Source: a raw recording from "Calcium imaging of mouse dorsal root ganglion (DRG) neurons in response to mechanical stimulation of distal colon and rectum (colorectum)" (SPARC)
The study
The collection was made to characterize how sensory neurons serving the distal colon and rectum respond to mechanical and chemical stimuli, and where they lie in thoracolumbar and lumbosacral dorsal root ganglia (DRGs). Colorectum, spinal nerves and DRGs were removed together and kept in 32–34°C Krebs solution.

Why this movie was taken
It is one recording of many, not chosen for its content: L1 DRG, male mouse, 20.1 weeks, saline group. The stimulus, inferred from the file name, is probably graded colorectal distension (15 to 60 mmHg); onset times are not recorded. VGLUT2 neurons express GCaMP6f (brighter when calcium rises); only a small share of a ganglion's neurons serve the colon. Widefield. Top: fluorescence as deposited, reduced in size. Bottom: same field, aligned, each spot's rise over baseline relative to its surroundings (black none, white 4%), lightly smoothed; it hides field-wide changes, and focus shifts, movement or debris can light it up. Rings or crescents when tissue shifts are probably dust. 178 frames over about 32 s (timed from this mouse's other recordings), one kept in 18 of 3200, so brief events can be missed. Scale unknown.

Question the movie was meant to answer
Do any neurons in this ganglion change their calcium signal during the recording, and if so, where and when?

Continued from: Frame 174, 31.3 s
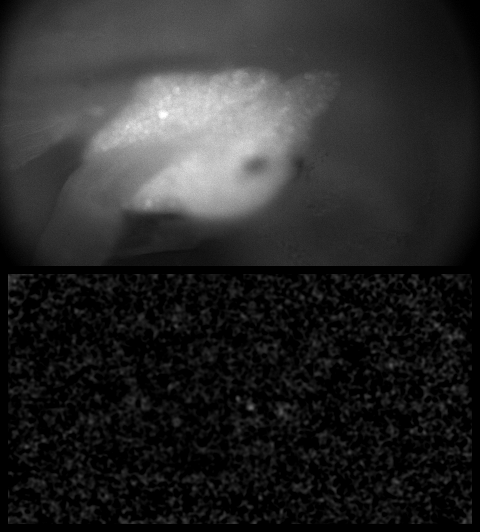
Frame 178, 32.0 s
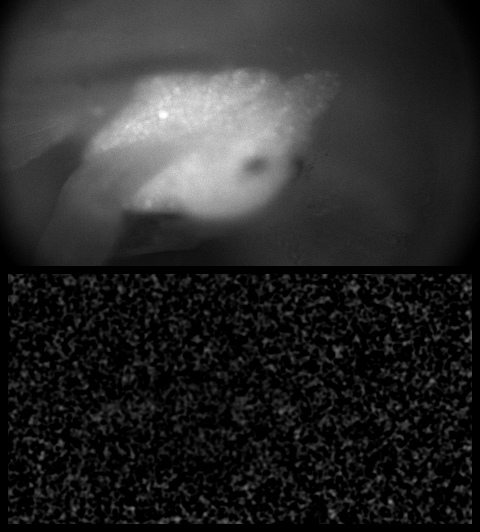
The larger neuron in the ganglion body has nearly finished clearing its calcium: its remnant weakens in place from 31.3 s and is close to background by 31.8–32.0 s. With its small neighbour reduced to at most a trace, extrusion and uptake have probably caught up after spiking stopped.

The weak patch near the ganglion's edge, beyond the dark spot, instead tightens into a compact spot, strongest at 31.8 s and still present at 32.0 s, when the frame is grainier throughout. Strengthening while its neighbours fade makes a small transient from a few spikes more plausible than I allowed at 31.3 s, but slight movement beside the dark spot remains possible, and its decay falls outside the recording.

The recording ends with no strongly active soma. Over 32 s, a few neurons raised calcium, with staggered onsets, partial overlap and different durations, and some of them more than once, while most stayed quiet. Spontaneous firing or sparse afferent drive could explain this; without stimulus timing, no response can be assigned to the colon.

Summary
The L1 ganglion houses sensory somata whose peripheral axons carry stimulus-driven spikes. When spikes invade a soma, voltage-gated channels admit calcium and GCaMP6f brightens; pumps, exchangers and mitochondrial uptake then lower the load. Here most somata stayed quiet and a few became active, with staggered onsets and partial overlap. A neuron near the tapering end was already raised at 0.0 s, halved by 1.8 s, rose again at 2.4–2.5 s and 3.6–3.8 s, then faded by about 7.6 s. A neuron at the opposite end rose from 5.2 s, climbed until about 10.8 s, held to about 15 s and recovered by 21.5 s. A small soma beside the very bright one was active twice, at about 7–12 s and 17.5–23 s, with weak returns near 28 and 30.5 s. A neuron in the ganglion body near the dark spot rose from 24.1 s, peaked at 26.8–28.9 s and had nearly cleared by 32.0 s, perhaps after a smaller rise at 11–12 s; its small neighbour was up faintly at 24 s and again at 29.6–31.3 s. Spike trains of different lengths probably explain these time courses.

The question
Yes: a few neurons changed their calcium signal, and the movie shows where and when, but only partly settles how many. The opposite-end neuron is clearest (5.2–21.5 s, well seen at 12.3 s). The tapering-end neuron (0.0–7.6 s), the small soma beside the very bright one (7–12 and 17.5–23 s) and the ganglion-body neuron (24.1–31.8 s) are well supported. Probable are the latter's small neighbour, a site near the base of the tapering end (4.3–5.6 and 8.5–16.8 s), a lower-edge site (5.5–14.6 s) and a faint soma where the upper tissue meets the tapering end (20.4–24.4 s). Patches in the smooth lower tissue, at the dark spot and at the nearby edge (still up at 32.0 s) remain uncertain because focus or movement could contribute. In a shear-flow recording of the same plane, the small soma and the soma where the upper tissue meets the tapering end also light up, so their activity is not specific to distension. Without stimulus times, none can be called a colonic response.

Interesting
1. Neurons differed greatly in calcium duration: the tapering-end cell rose and fell repeatedly within eight seconds, while the opposite-end cell stayed above half its peak for about eleven. Single-spike transients in such ganglia recover in one to two seconds (PMC6513768), so the long signal could reflect sustained firing, or slow buffering and mitochondrial release. I am confident of the difference, not its cause. Paired soma recording with imaging, then blocking mitochondrial uptake, would separate them.

2. Several cells were probably active together at 8–12 s, yet they started and stopped at different times. Five-second pressure steps, as this method has used elsewhere (PMC6513768), might have given shared onsets; none stands out. Independent spontaneous firing is likely, but afferents with staggered thresholds are possible. Confidence is moderate, as few cells were seen. Repeating synchronized distension and no-stimulus runs, then silencing the colonic nerve, would test this.

3. The small ganglion-body cell was active twice beside a larger neuron, first as that neuron began to rise and again as it fell. Coincidence is likely: neurons showed no dye coupling to neighbouring cells' satellite glia in three-month mice, only from eight months (PMC9916822), and glial calcium was not locked to neuronal firing in naïve mice (PMC11024818). Confidence in coupling is low. Stimulating one soma with and without gap-junction or purinergic blockers would test it.

